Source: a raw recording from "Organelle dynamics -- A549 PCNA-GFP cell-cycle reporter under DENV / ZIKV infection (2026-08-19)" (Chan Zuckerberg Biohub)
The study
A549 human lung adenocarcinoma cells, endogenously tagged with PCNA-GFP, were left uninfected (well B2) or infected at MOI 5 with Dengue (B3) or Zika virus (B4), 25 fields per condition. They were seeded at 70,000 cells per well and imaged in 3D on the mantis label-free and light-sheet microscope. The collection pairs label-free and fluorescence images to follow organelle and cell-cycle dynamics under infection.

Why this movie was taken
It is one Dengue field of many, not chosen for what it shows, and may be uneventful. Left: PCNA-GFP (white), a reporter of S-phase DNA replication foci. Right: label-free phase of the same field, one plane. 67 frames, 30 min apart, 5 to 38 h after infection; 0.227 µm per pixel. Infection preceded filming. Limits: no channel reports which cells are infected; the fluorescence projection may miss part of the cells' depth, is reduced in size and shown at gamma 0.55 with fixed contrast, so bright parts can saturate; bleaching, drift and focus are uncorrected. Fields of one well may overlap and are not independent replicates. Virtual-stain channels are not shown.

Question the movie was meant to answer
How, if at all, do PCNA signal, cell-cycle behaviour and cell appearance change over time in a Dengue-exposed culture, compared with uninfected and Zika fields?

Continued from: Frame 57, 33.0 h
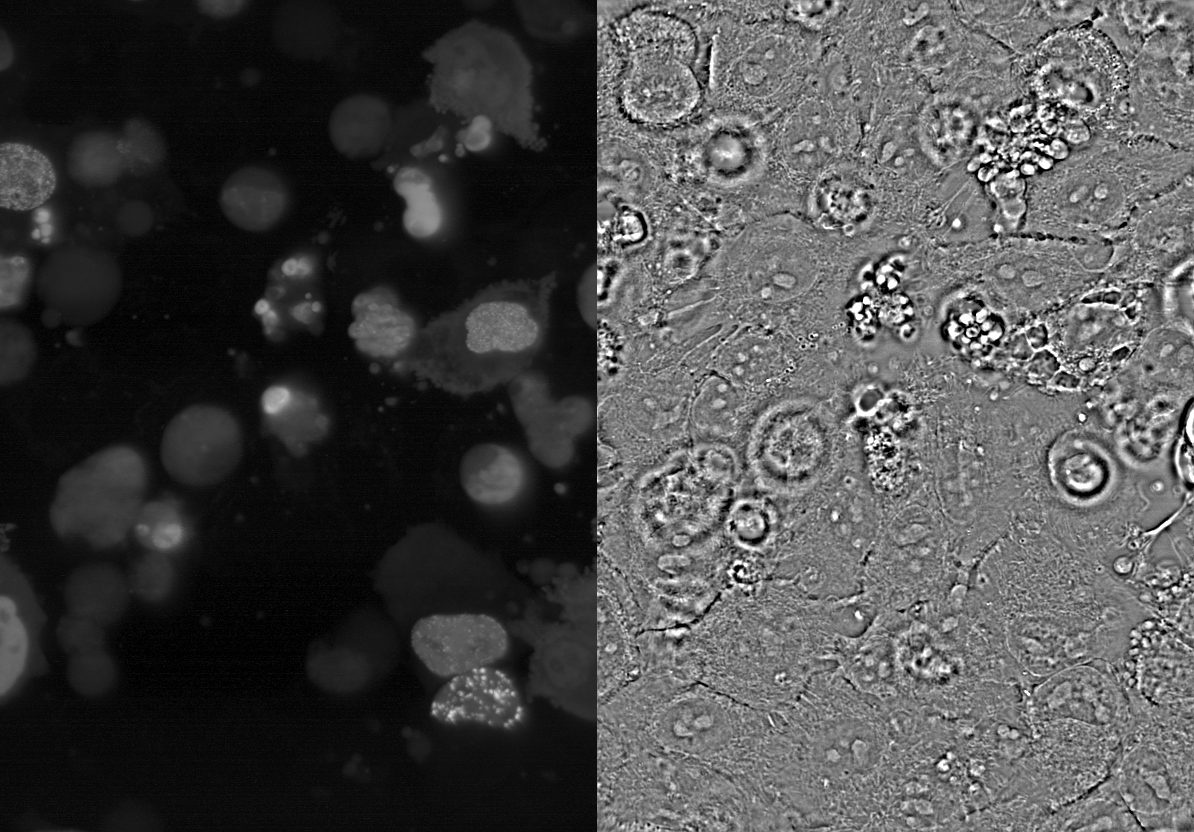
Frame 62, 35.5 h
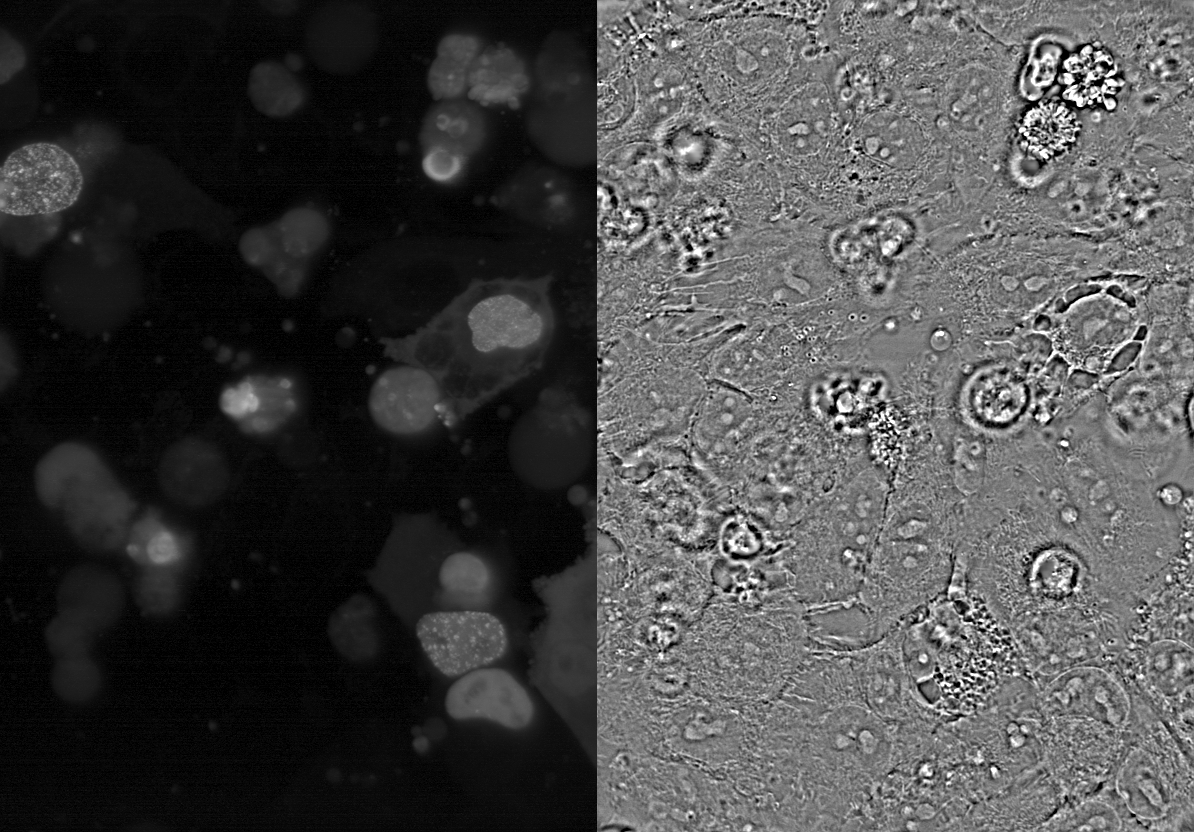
Survivors keep moving through the cycle, while several cells now die or come under visible stress. The lower-right nucleus drops from dense late-S clusters at 33.0 h to a few foci at 33.5 h and smooth PCNA by 34.0 h, consistent with clamp unloading and G2 entry. It first showed foci at 15.5 h, so its S phase took about 18.5 h, far beyond the 7.2 h measured in HeLa cells (PMC3447815). Its partner regains clear foci from about 33.5 h, so it was still in S phase and had passed through a lull; in HeLa, focus volume also drops sharply and rises again as replication shifts to the nuclear edge (PMC3447815). The upper-left nucleus also coarsens.

At lower left, a cell without detectable tag is in clear anaphase at 35.0 h, two chromosome sets apart, and has flattened by 35.5 h. The untagged two-lobed cell no longer appears rounded, consistent with division.

The right-of-centre cell keeps its replication foci while clear compartments ring its nucleus more distinctly, favouring vacuoles. Below centre, another cell turns foamy from 34.0 h. Flavivirus-related ER stress could vacuolate cells, but is unproven here.

At the top, a ragged cell with cell-wide PCNA, probably a daughter from 23.0 h, contracts into blebs by 34.0 h, consistent with death. The right-edge cell stays spread with PCNA in its cytoplasm and a faint nucleus, like earlier daughters here after division.

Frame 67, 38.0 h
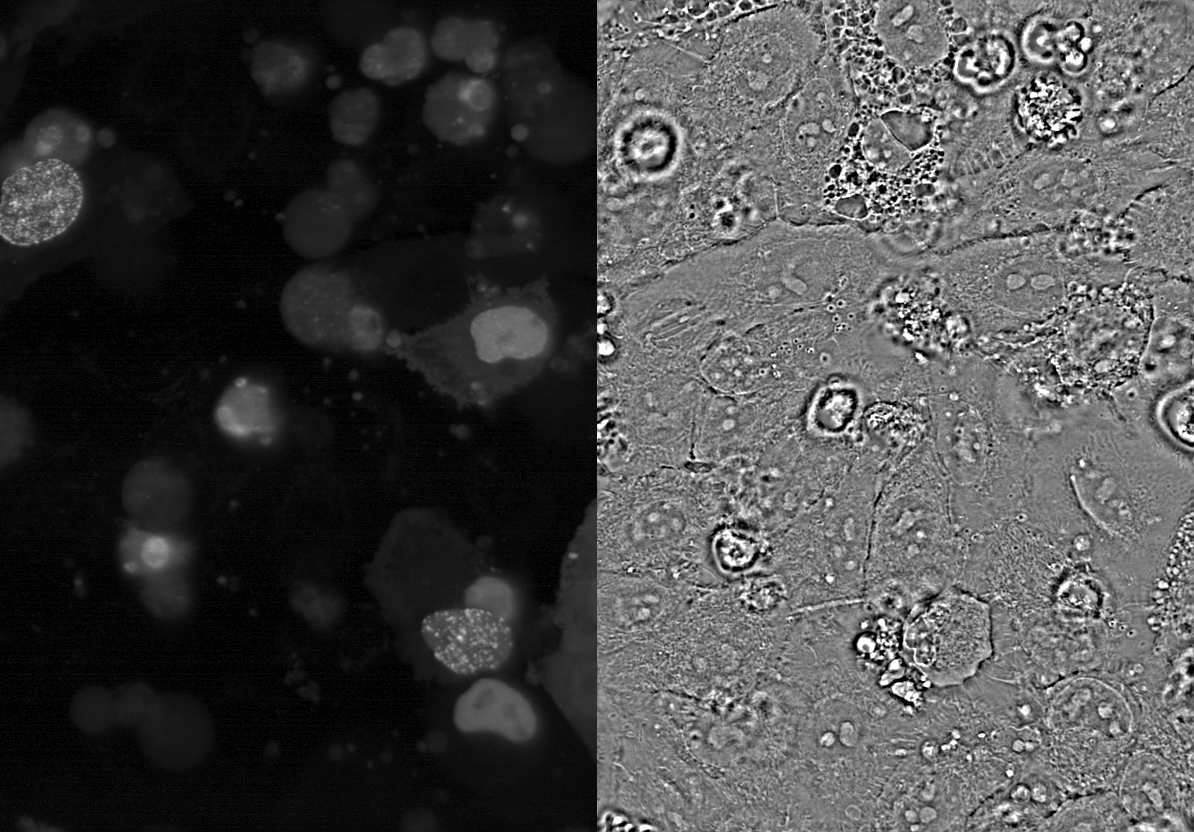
Vacuolation now leads to death in one cell, and may be reversible in another. The foamy cell below centre shrinks from 36.0 h, loses its spread body by 37.0 h and leaves compact refractile debris by 37.5 h, about three hours after foaming began. The sharply outlined round body beside the debris at 38.0 h could be a swollen remnant or a retracting neighbour. By contrast, the right-of-centre cell loses its large clear compartments by 37.5 h while its nucleus turns smooth and intact. It has probably left S phase, although focus may hide fine foci. A top-centre cell becomes foamy from 36.5 h, with larger vacuoles by 38.0 h.

The lower-right replicating nucleus gathers coarse late-S clusters, the upper-left one coarsens too, and the G2 nucleus below stays intact without dividing. Large PCNA-filled bodies appear and vanish near the centre, probably drifting corpses.

By the end, death has depleted the tagged cells without a uniform cycle arrest. Attributing this to Dengue requires the uninfected and Zika fields.

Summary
PCNA is the sliding clamp of DNA replication. It gathers into foci as origins fire, shifts to fewer, larger clusters late in S phase, becomes smooth when clamps unload for G2, and fills the cell when the envelope opens at mitosis. From 5 to about 15 h, this A549 layer cycled: cells entered and left S phase, and tagged cells divided at 9.5, 10.5–11.0, 12.0, 13.0 and 17.0 h. Death became clear from 15.5–16.0 h. Nuclei collapsed, cells blebbed and PCNA leaked or broke into bright bodies, often within an hour, consistent with apoptosis. It spread through the centre by 21 h and dispersed by 22.5 h; most tagged deaths began between about 20.5 and 28 h, in S phase, in G2 and in cells that had shown no foci since 5 h. Two tagged cells still divided, at 22.5–23.0 and probably 31.5 h. Vacuolation appeared from 32 h. By 38 h only about four tagged nuclei were clearly intact, two still replicating, whereas many cells without detectable tag remained spread.

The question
The cycle is not uniformly arrested: survivors complete S phase at 22.5, 28.5 and 34.0 h, and two nuclei still carry foci at 38.0 h. PCNA goes from numerous intact nuclei to a few live ones among PCNA-filled corpses, and a flat layer becomes blebbing, rounded and later vacuolated. In comparison, refractile, rounded material rose from about 3 to 19% of the phase area here and from 4 to 20% in a second Dengue field, but ended at about 0.5–3% in three uninfected fields, where tagged cells kept replicating and dividing. One Zika field rose more slowly, to about 10% at 28 h and 18% at 38 h. Heavy death therefore accompanies virus exposure and appears earlier with Dengue. There is one well per condition, two uninfected fields were sparser, and no cell is marked as infected, so the cause in any cell is unproven.

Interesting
1. Death seems concentrated in PCNA-GFP-positive cells: most corpses at 28.5 h contain PCNA, while untagged cells stay flat and still divide or enter mitosis at 25.5, 30.0, 33.0 and 35.0 h. Tagged cells survive in uninfected fields, so light on the tag alone is an unlikely cause; a more susceptible tagged clone is possible. Confidence is moderate, because corpses are easier to find with signal. Compare survival by tag status with viral antigen staining.

2. S phase is long, and G2 is often cut short by death rather than blocked. S phases seen from start to end took about 12, 14.5, 15.5 and 18.5 h, and one exceeded 20 h; several uninfected nuclei took about 13–16 h, so slowing by Dengue is not established. Early G2 lasted about 2–5.5 h, as in uninfected cells. Later cells died after 2.5–4.5 h or divided after 2 and about 5.5 h; one stayed undivided for at least 8 h. Confidence is low with so few cells. Measure S and G2 length across fields with damage markers.

3. Vacuolation had different outcomes: one cell died about three hours after foaming, another lost its large compartments by 37.5 h. ER swelling or macropinocytosis is possible; Dengue triggers the unfolded protein response in A549 cells (PMC2045667). Confidence is high for foaming, low for recovery. Use ER and endosome markers with viral staining.

